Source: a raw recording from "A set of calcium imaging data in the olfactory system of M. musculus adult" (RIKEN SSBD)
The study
The authors use in vivo two-photon GCaMP imaging at several levels of the adult mouse olfactory system, from sensory neurons to mitral/tufted cells, to compare activity during nasal airflow (natural breathing, artificial sniffing or continuous flow) and during odors at several dilutions.

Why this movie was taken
It is one recording of a mixture and concentration series. Olfactory bulb mitral/tufted cells (dendrites in glomeruli, inferred) were imaged with an ethyl hexanoate + benzaldehyde mixture, 1:10000 (from the file label; proportions unknown), under continuous airflow instead of sniff pulses (also from the label); the odor itself may be pulsed. Stimulus times are not recorded; onset of the first of six presentations is put at about 48 s, inferred from sampled trials of the series. Both panels show the same 509 x 24 µm strip. Top: GCaMP fluorescence (gray). Bottom: dF/F against the mean of 41-46 s: black no change, red +30%, yellow +80%, white +150% or more, blue -25%, cyan -50%. 188 frames, 0.106 s apart, each the mean of 3 scans: a 41.0-60.8 s excerpt of a 315 s recording. No motion or bleaching correction.

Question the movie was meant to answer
Does fluorescence change along the strip around the inferred odor time under continuous airflow, and if so where, when and in which direction?

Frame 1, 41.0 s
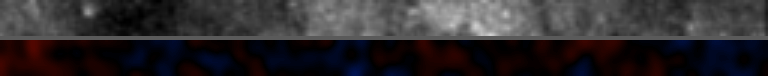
The strip crosses the olfactory bulb's input layer, where mitral and tufted cells probably send apical dendritic tufts into glomeruli. Each glomerulus gathers axons from sensory neurons expressing the same odorant receptor; their glutamate depolarizes the tufts, calcium enters, and GCaMP brightens. Periglomerular and other local interneurons, known from other work, inhibit both the sensory terminals and the tufts, so an odor can raise calcium in one glomerulus and lower it in another. Sniffing normally delivers odor in pulses and also drives some sensory neurons mechanically. Continuous airflow removes that rhythm, so the test is whether the ethyl hexanoate and benzaldehyde mixture still moves calcium, and in which direction.

About 7 s before the inferred odor onset, the tissue appears to be at rest. Resting GCaMP signal is uneven: a bright stretch just past mid-strip, about 70 µm long, is the size of one glomerular tuft or two small ones, and a dark gap nearer one end could be sparsely labelled tissue or a vessel. Brightness here reflects expression and focus as well as calcium, although glomeruli are also known to differ in their basal, partly airflow-driven activity [PMC13116878]. Relative to baseline, only weak patches of increase and decrease appear, slightly positive at one end and slightly negative at the other. No glomerulus-sized domain stands out, so this is probably noise plus small spontaneous fluctuations, perhaps with airflow-driven tone already included in the baseline.

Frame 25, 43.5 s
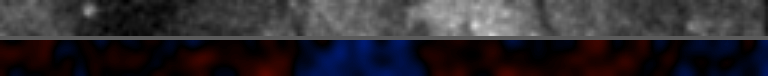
The tufts are still in their pre-odor state, but their resting calcium wavers in glomerulus-sized blocks, which corrects my earlier reading of the baseline as mostly noise. At the sparse end of the strip, a domain roughly 50 µm long dips by a little over 10% at 41.9 s, rises by about 15% at 43.1 s and is nearly back to baseline by 43.5 s. The moderately bright domain before the brightest stretch sits slightly high from 41.4 to 42.3 s, then slightly low through 43.5 s. The brightest domain and the tissue beyond it are also 5-10% low while the end domain is high.

Opposite halves of a domain rise and fall together while different domains take different courses, and landmarks such as the small bright spot stay put, so neither pixel noise nor whole-field focus drift is a likely main cause. Mitral and tufted cells sharing a glomerulus are known to synchronize through gap junctions and spilled-over glutamate, so each block is probably one glomerulus's shared spontaneous activity. With no net trend, an odor response must be larger or longer-lasting than these swings.

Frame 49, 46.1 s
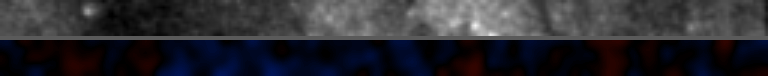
The tufts remain at rest, and their domains keep fluctuating separately. The end domain next to the sparse gap dips by just under 10% at 44.3-44.6 s, is above baseline by 44.8 s, is nearly level by 45.2 s and dips by about 10% again at 45.5-45.6 s. At 45.7 s the brightest domain is slightly low while its neighbour beyond the thin dark seam is high, with the sign flipping at the seam. That match between activity and anatomy strengthens the case that these are separate glomeruli, with the seam probably a thin cell-poor border or a small vessel.

Such quick reversals suggest brief bursts of shared firing and calcium clearance, perhaps driven by ongoing airflow or spontaneous receptor input; pixel noise cannot account for them alone, because it would not move a whole domain together. By 46.1 s only weak, patchy deviations remain. The baseline average spans almost this whole period, so my earlier "no net trend" was partly built in; the swings of about 10-15% are the useful yardstick for an odor response.

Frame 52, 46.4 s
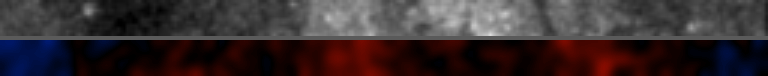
Two glomerular domains gain calcium together while the end domain beside the sparse gap stays slightly low. The moderately bright domain goes from about 5% below baseline at 46.2 s to about 5% above it at 46.3 s and nearly 10% above at 46.4 s. The domain beyond the thin seam climbs over the same frames to a similar level, with one spot somewhat higher, while the brightest domain between them rises only weakly. The end domain sinks to about -7%.

A climb of this kind over about 0.2 s fits a synchronized burst in the tufts, since calcium enters quickly during firing and clears more slowly. Shared excitatory drive, perhaps from airflow, could lift both domains; inhibition through local interneurons might lower the third, though a lull in its own input would look the same. Opposite signs with landmarks in place argue against a uniform brightness change. The rise does not exceed the earlier swings and precedes the inferred odor time by over 1 s, so it is probably spontaneous unless it persists.

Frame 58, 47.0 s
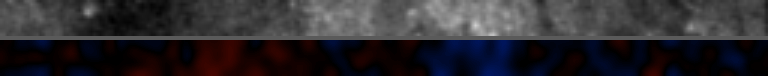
The tufts let the paired rise at 46.4 s go, so it was probably spontaneous rather than the start of an odor response. The moderately bright domain stays modestly high, by 3-8%, for about half a second, through 46.9 s, and is nearly level at 47.0 s. The domain beyond the seam is already slightly low at 46.9 s.

The end domain stays 5-10% low through 46.7 s, jumps to about 7% above baseline at 46.8 s, holds for one more frame and is back near baseline at 47.0 s. A burst of shared firing after a lull could do this, because calcium enters within milliseconds. The brightest domain instead falls from about 6% high at 46.8 s to about 5% low at 47.0 s. The GCaMP variant is not recorded; dendritic GCaMP6f is known to take roughly 0.3 s to lose half its signal after a short burst [PMC5138832], so a reversal in 0.2 s needs a real lull in tonic firing or some help from noise or slight axial tissue movement. I therefore leaned too heavily on calcium clearance to explain the earlier quick reversals.

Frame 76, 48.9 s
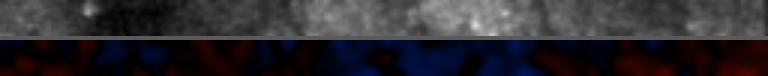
The tufts have not yet made a recognisable odor response, although the inferred onset at about 48 s has passed. The domain beyond the thin seam reaches about +10% at 47.4 s but is nearly level by 47.5-47.7 s, and the end domain dips to about 12% below baseline at 47.8-47.9 s before recovering at once. Both changes precede the inferred onset and are brief, so they fit the spontaneous bursts and lulls seen earlier; a slight focus shift could contribute.

The brightest domain is mostly about 5% low from 48.2 to 48.9 s, deepest at nearly 10% at 48.3 s. Early inhibition through local interneurons could do this, but the domain was similarly low at 47.0 and 47.7 s, so the dip cannot be assigned to the odor. The weak gains toward the far end at 48.9 s are also within the earlier range.

The silence does not show that these glomeruli ignore the mixture: odor must travel to the nose, cross the mucus and activate sensory neurons, and the onset time is itself inferred. Any real response should outlast this flicker.

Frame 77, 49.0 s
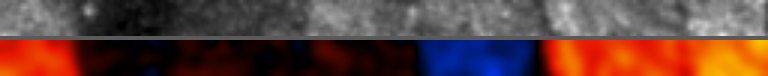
The olfactory bulb now probably answers the odor, with excitation in some glomeruli and perhaps suppression in one. Within a single 0.1 s frame, calcium jumps about 35-40% in the end domain and about 40% in the domain beyond the thin seam, rising to nearly 60% toward the far end. That inner step suggests I had treated two glomeruli as one. Receptor axons tuned to a mixture component probably depolarize these tufts together. The sparse stretch and moderately bright domain stay near baseline, as expected if their receptors bind neither odorant well at this dilution.

The brightest domain, already about 5% low, sinks to about 15% below baseline up to its borders. Interneurons recruited by active neighbours could silence tonic firing there, or the odor could reduce the domain's own tonic sensory input. The drop goes only a little beyond its resting dips of nearly 10%, so one frame cannot settle it, but stable landmarks and quiet intervening tissue argue against movement as the cause. The rises far exceed the earlier swings of about 10-15%; persistence remains to be tested.

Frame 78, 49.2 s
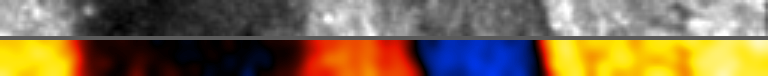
The odor response is growing and recruiting another glomerulus. The moderately bright domain, near baseline at 49.0 s, rises to about 40% above it roughly 0.1 s after the first domains. I was wrong to suggest that its receptors bind the mixture poorly; they may simply respond later as odor builds up in the mucus. In other work each glomerulus has its own onset latency, spread over about 150 ms and probably set by its sensory input [PMC6397951], but slower relay through local excitatory cells could also delay it.

The early responders keep gaining calcium: the end domain doubles its rise, to about 80%, and tissue beyond the seam reaches a similar level, with about 100% at the far end. This continued climb fits sustained firing plus GCaMP's own rise time, and makes flicker unlikely.

The brightest domain sinks further, to about 20% below baseline, between two excited neighbours, which now rival or outshine it. Being flanked by active glomeruli is what lateral inhibition would predict, but it does not single that out: imaging of glutamate and calcium together found that suppressed tufts nearly always had lost glutamate input too [PMC8059884], so reduced sensory drive fits equally well. The sparse stretch stays near baseline, so the changes are glomerulus-specific.

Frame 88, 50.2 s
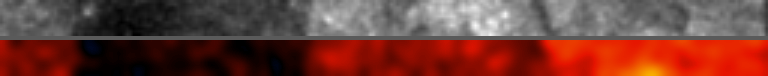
The odor response comes in two waves rather than as steady excitation, so I was wrong to infer sustained firing from its early climb. The moderately bright domain peaks near +100% at 49.3 s, falls to about +15% by 49.7 s, rebounds to about +75% at 49.9 s and is near +20% again at 50.2 s. The end domain peaks at the same times, with a trough near +25% at 49.6 s. The tissue beyond the seam shares the rhythm less deeply: from about +90% it dips to +50-55% at 49.6 s, returns to about +90% at 49.9 s and drops to about +35% by 50.2 s. The two waves are about 0.6 s apart everywhere.

The brightest domain runs opposite to all of them: about 20-25% low at 49.3 s, up to slightly above baseline at 49.6 s, about 20% low again at 49.9 s and about 20% above baseline at 50.2 s. Suppression that tracks each wave of its neighbours could be inhibition driven by their firing; a pulsed odor that cuts its own tonic input would look the same. The shared timing points to a common rhythm in the input, such as uneven odor arrival or breathing-linked drive, although a network cycle of inhibition and rebound is possible. Falls of up to half in 0.1 s are plausible for a fast GCaMP after brief firing, and opposite signs across sharp borders argue against tissue movement as the main cause.

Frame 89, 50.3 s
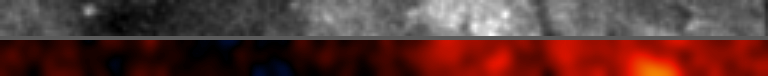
The odor-driven calcium is fading in most glomeruli while the initially suppressed one has swung into net excitation. The moderately bright and end domains lose most of their remaining signal, falling from about +15-20% to within 5-10% of baseline. Tissue beyond the seam drops from about +35% to +20-30%, apart from one small patch still near +40-55%, perhaps a tuft or cell cluster with longer firing or slower clearance.

The brightest domain instead holds at about +20%, the level it reached at 50.2 s, so calling it simply suppressed was too narrow: it was low during each wave, then overshot. Post-inhibitory rebound, or weaker inhibition as its neighbours quieten, could produce this sequence, as could delayed excitation of its own sensory input. Its rise has already flattened while its neighbours still fall. The neighbouring sparse tissue and the small landmark spot stay close to baseline, so the overshoot belongs to this glomerulus rather than to a brightness change along the strip.

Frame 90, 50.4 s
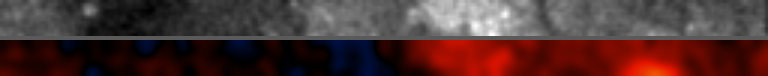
The early-responding glomeruli keep losing calcium while the initially suppressed one holds its late excitation. Beyond the seam, most tissue falls from about +20-30% to +10-20%, and the far end halves to about +10%, so the drive that was strongest there has probably ended, leaving calcium to be cleared. The small patch dims more slowly and still reaches about +40-45% at its centre, which fits longer firing or slower calcium clearance in a few processes.

The brightest domain stays near +20%, now above most of its neighbours. Release from inhibition and delayed sensory excitation both still fit.

Part of the moderately bright domain slips to about 5% below baseline. That could be inhibition after its bursts, perhaps from the newly active neighbour, but it is within the pre-odor range.

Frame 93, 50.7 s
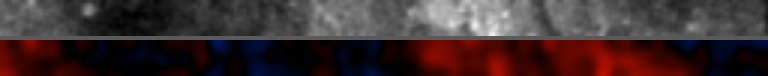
The glomeruli are returning toward rest, and the late excitation of the initially suppressed one is now waning too. The brightest domain slips from about +20% to about +12%, without dropping back to its early low. A rebound after inhibition would be expected to fade like this, but so would a brief, delayed sensory input, so its cause stays open.

The small patch beyond the seam loses calcium steadily, its centre going from about +45% through +35% at 50.6 s to under +20%. During the second wave it was no brighter than the tissue around it, and it pulled ahead only because that tissue fell faster; a larger starting load would not do this, so its processes more likely fired longer or clear calcium more slowly. The far end reaches baseline by about 50.6 s, while tissue nearer the seam holds near +15%. Their different decay supports separate glomeruli there.

The moderately bright domain hovers around baseline, and the end domain's slight gain is within earlier flicker, so neither shows a new wave of odor-driven firing.

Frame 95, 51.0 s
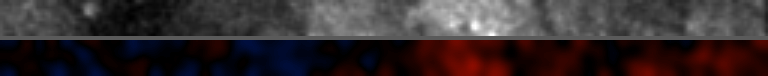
The early-responding glomeruli have nearly finished clearing their calcium, leaving the initially suppressed one as the main domain still active, though only weakly. Just beyond the seam, the tissue falls from about +15% to within 5% of baseline, and its small patch follows to about +10% or less. That smooth decline fits calcium clearance after firing stopped. The end domain also levels off, with no new wave.

The brightest domain eases from about +12% to about +9%. It has now been above baseline for about 0.9 s, longer than any comparable pre-odor rise. Its signal has halved in roughly 0.5 s, which slow calcium and GCaMP decay could explain alone; some firing may continue there, from delayed sensory input or reduced inhibition, but the trace does not require it.

The far end edges from baseline to about +5-7%, and the moderately bright domain is at most a few percent low at 50.8-50.9 s. Both remain within the resting flicker, so neither shows fresh excitation or lasting inhibition.

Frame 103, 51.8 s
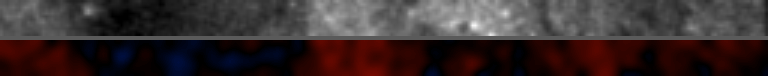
The initially suppressed glomerulus is now ending its late excitation, so the first odor response has largely run its course. The brightest domain lingers near +10% through 51.3 s, with a slight bump to about +12%, then eases to about +6% by 51.5-51.6 s and near baseline by 51.8 s. After the faster fall before 51.0 s, this low plateau suggests weak continued firing rather than clearance alone. Its elevation has lasted about 1.5 s in all, which seems long for a single post-inhibitory rebound burst, so delayed sensory drive or prolonged release from inhibition becomes somewhat more likely.

The moderately bright domain goes from slightly below baseline at 51.4 s to nearly +10% at 51.7-51.8 s, as its neighbour fades. Relief from mutual inhibition could link them, but a rise this size matches the pre-odor swings. The end domain and far tissue also fluctuate within that range, so spontaneous activity or slight movement suffices, with no clear second odor-driven wave.

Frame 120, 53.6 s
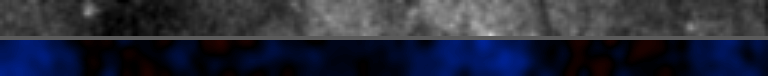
The glomeruli return to resting fluctuation, but the end domain, one of the first to respond, passes through an unusually long low spell. It falls from about +7% at 51.8 s to about 10% low by 52.4 s and is still 10% low at 53.6 s, easing to about 5% low at 52.6-52.8 and 53.3-53.4 s. The depth matches earlier dips, but about 1.2 s is longer than those lasted. Lingering interneuron inhibition, weaker transmitter release from adapted sensory axons, or afterhyperpolarization of the tufts could each lower tonic calcium there, as could a longer spontaneous lull. Slow focus drift could also contribute, although other domains still rise above baseline.

The brightest domain reaches about +10% at 53.2 s, then drops to about 10% low by 53.6 s. Its neighbours are not strongly excited this time, so this dip does not repeat the odor-linked suppression and is probably spontaneous or movement-related. Tissue beyond the seam brightens only briefly, by about 7%, at 52.6 s. No second odor wave appears.

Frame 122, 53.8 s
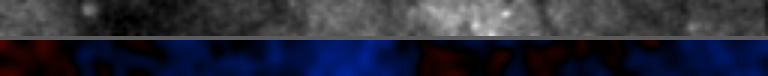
The glomeruli are still in resting fluctuation, and the end domain ends its long low spell. It is still about 10% low at 53.7 s, then is slightly above baseline one frame later. Bleaching or adapted sensory axons would not reverse that abruptly. Resumed shared firing after a lull could, as at 46.8 s, though slight movement may add to it.

The brightest domain likewise recovers from about 10% low to baseline over 0.2 s, so its dip was brief. The moderately bright domain moves the other way, sinking from near baseline to about 10% low. Mutual inhibition between these neighbours could produce the exchange, but every change stays close to the pre-odor range, so independent fluctuation suffices. The far end stays about 8-10% low, and no second odor wave appears.

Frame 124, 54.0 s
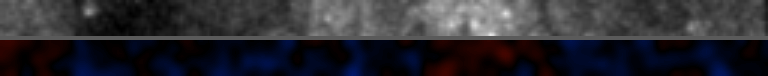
The glomeruli stay in resting fluctuation, and the exchange between neighbours that I raised at 53.8 s now looks more like independent activity than mutual inhibition. The brightest domain climbs only to about 5% above baseline at 53.9 s and stays slightly up at 54.0 s. The moderately bright domain nevertheless recovers over the same 0.2 s, from about 10% low to within about 5% of baseline. If the brighter glomerulus were holding it down through local interneurons, its calcium should stay low while that neighbour remains active, although a delay in the inhibitory circuit or in GCaMP could blur the relation, and the neighbour's own gain is small.

The end domain stays near baseline after its recovery at 53.8 s, consistent with a brief fluctuation. The far end is also less depressed than before. All these shifts fit within the pre-odor range, so small spontaneous bursts or slight movement suffice, and no second odor wave appears.

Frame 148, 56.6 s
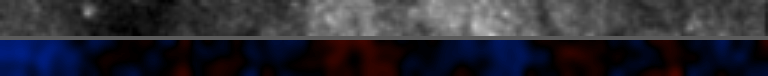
The glomeruli stay in resting fluctuation, with no renewed odor wave. The moderately bright domain rises to about 7% above baseline at 54.8 s, is about 7% low by 55.3 s and is slightly up again at 56.6 s. The brightest domain is about 5% low at 54.9 and 56.6 s, but near 55.5 s both are raised, so strict mutual inhibition still fits poorly; small independent bursts suffice. The sparse stretch, quiet until now, dips by about 8% at 55.4 s and rises by as much at 55.9-56.0 s, so it also contains responsive processes.

The end domain dips to about 10% low at 55.1 s, rises to about 8% high at 55.5 s, then falls to about 10% below baseline at 56.6 s. A lull in shared firing could do this, and it has dipped this far and recovered before.

Since the response ended, no domain has shown swings like those at 49.3-50.2 s. Rhythmic tissue movement should continue without odor, so it becomes an even less likely cause of those waves; odor-driven firing patterned by the input, the local network or breathing fits better.

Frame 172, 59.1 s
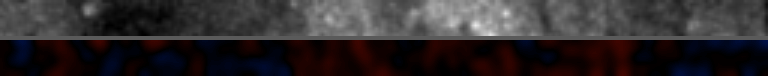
The glomeruli remain in resting fluctuation about 10 s after the odor response began, with no second wave and no clear after-effect. The end domain recovers from its 10% dip to near baseline by 56.9 s, sits mostly 5-10% low from 57.5 to 58.5 s, then rises to about 8% above baseline at 58.9 s. The brightest domain and the tissue just beyond the seam dip together by about 5-10% at 57.4 s, while the far end rises by about 5% across a sharp border. That split supports a separate glomerulus at the far end, with its own spontaneous input.

The brightest domain averages about 4% low over these 2.5 s, which could be slightly weaker tonic drive or a small focus shift. At 57.8 s most domains are slightly low at once, so not all resting variation is glomerulus-specific; shared airflow-driven or modulatory input could do this, as could movement. By 59.1 s the three central domains are level or a few percent high, which argues against appreciable bleaching or persistent inhibition there. The tufts have apparently cleared their odor-evoked calcium and regained their pre-odor state.

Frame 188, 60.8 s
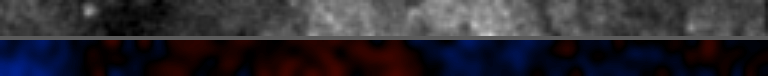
The glomeruli end this excerpt in resting fluctuation, with no second odor wave. The moderately bright domain goes from slightly high at 59.4-59.5 s to 6-8% low at 59.6-59.7 s, and is about 5% high at 60.6-60.8 s. The brightest domain dips by nearly 10% at 60.3 s, largely recovers by 60.5 s and is about 5% low at the end. Its neighbours are not excited during the deeper dip, so lateral inhibition is not needed; a lull in firing or a slight focus shift would do.

The end domain stays 5-10% low from 60.0 to 60.8 s, another in a run of low spells since the response. A lasting after-effect in this glomerulus therefore remains possible, as reduced tonic drive or adaptation, but its average shift of about 4% is less than one ordinary fluctuation and the brightest and far-end domains are about 3% low as well, so slow drift is at least as likely.

Only the changes starting near 49.0 s, about 1 s after the inferred onset, clearly exceed this flicker: two waves of excitation in several glomeruli, and early suppression then late excitation in one. Linking them to the odor still rests on that inferred time and a single presentation.

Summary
In the olfactory bulb's glomeruli, sensory axons sharing one odorant receptor excite mitral and tufted cell dendrites, while local interneurons inhibit both. GCaMP therefore reports, with some lag, the balance of excitation and inhibition in each glomerulus. From 41.0 to 48.9 s, calcium wavered by up to about 10-15% in glomerulus-sized blocks. Opposite halves of each block moved together while blocks differed, so this is probably shared spontaneous firing rather than noise alone.

At 49.0 s the end domain and the tissue beyond the seam rose by 35-60%, while the brightest domain fell to about 15% below baseline. The moderately bright domain joined about 0.1 s later. Excitation peaked near +90-110% at 49.3 s, dipped at 49.6-49.7 s and peaked again near 49.9 s; the brightest domain fell to about -20% at each peak and returned to slightly above baseline between them. It then reversed to about +20% at 50.2-50.4 s, while the early responders were clearing their calcium, halved by 51.0 s and returned near baseline by 51.8 s. Resting fluctuation followed through 60.8 s with no second wave, although the end domain was often 5-10% low.

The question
Yes, with a limit on attribution. Fluorescence clearly changes around the inferred odor time, beginning at 49.0 s, about 1 s after the estimated onset. It rises in the end domain, the moderately bright domain and the tissue beyond the seam, and falls with each wave, then rises, in the brightest domain. The sparse stretch changes little. The 48.9, 49.0 and 49.2 s frames show the onset, 49.3-50.2 s the two waves, and 50.4 s the late excitation; 53.6 and 60.8 s show only resting-sized changes. The three companion recordings of the series respond in the same domains, with the same signs, within about 0.3 s of this time, which makes a chance event or movement unlikely. Attribution to odor remains inferential: no stimulus time is recorded, only one presentation is shown here, movement is uncorrected, and no odor-free trial was available. In the companions with one sniff per 0.6 s, the brightest domain follows every sniff by about 20-25% before the odor; that rhythm is absent here, so continuous flow removes the sniff-locked drive but not the odor response.

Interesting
1. The brightest glomerulus is suppressed at each wave and then excited for about 1.5 s. The companion with continuous flow repeats the sequence, with a shorter late phase. It is also the most strongly sniff-driven domain under pulsed flow, so the odor may be cutting a tonic airflow-driven input, or neighbours may inhibit it; other work found that suppressed tufts usually lose glutamate input too [PMC8059884]. I am fairly sure of the sequence, but unsure of the cause. Test by imaging sensory axons and tufts together, then blocking GABA receptors locally.

2. The excited domains show two waves about 0.6 s apart despite continuous airflow, with the brightest domain in opposition. The same pair recurs in the other continuous recording, and the spacing matches the artificial-sniff period, although no such rhythm is present here before the odor. Uneven or pulsed odor arrival, breathing-linked drive or a network cycle could each cause it. Confidence is high that the waves are real, low about their origin. Test by measuring nasal flow and odor concentration with a fast sensor, plus respiration, over all six presentations.

3. The moderately bright glomerulus starts about 0.1 s after the first responders. The lag is also about 0.1 s with this mixture under pulsed flow, but only 0.02-0.05 s with the reverse-labelled mixture, which drives this glomerulus harder. Lower receptor sensitivity to this blend, with slower local relay as an alternative, could explain this. Confidence is moderate, since the lag is about one frame. Test with faster imaging, each odorant alone and several concentrations; a sensitivity-based lag should shorten as concentration rises.

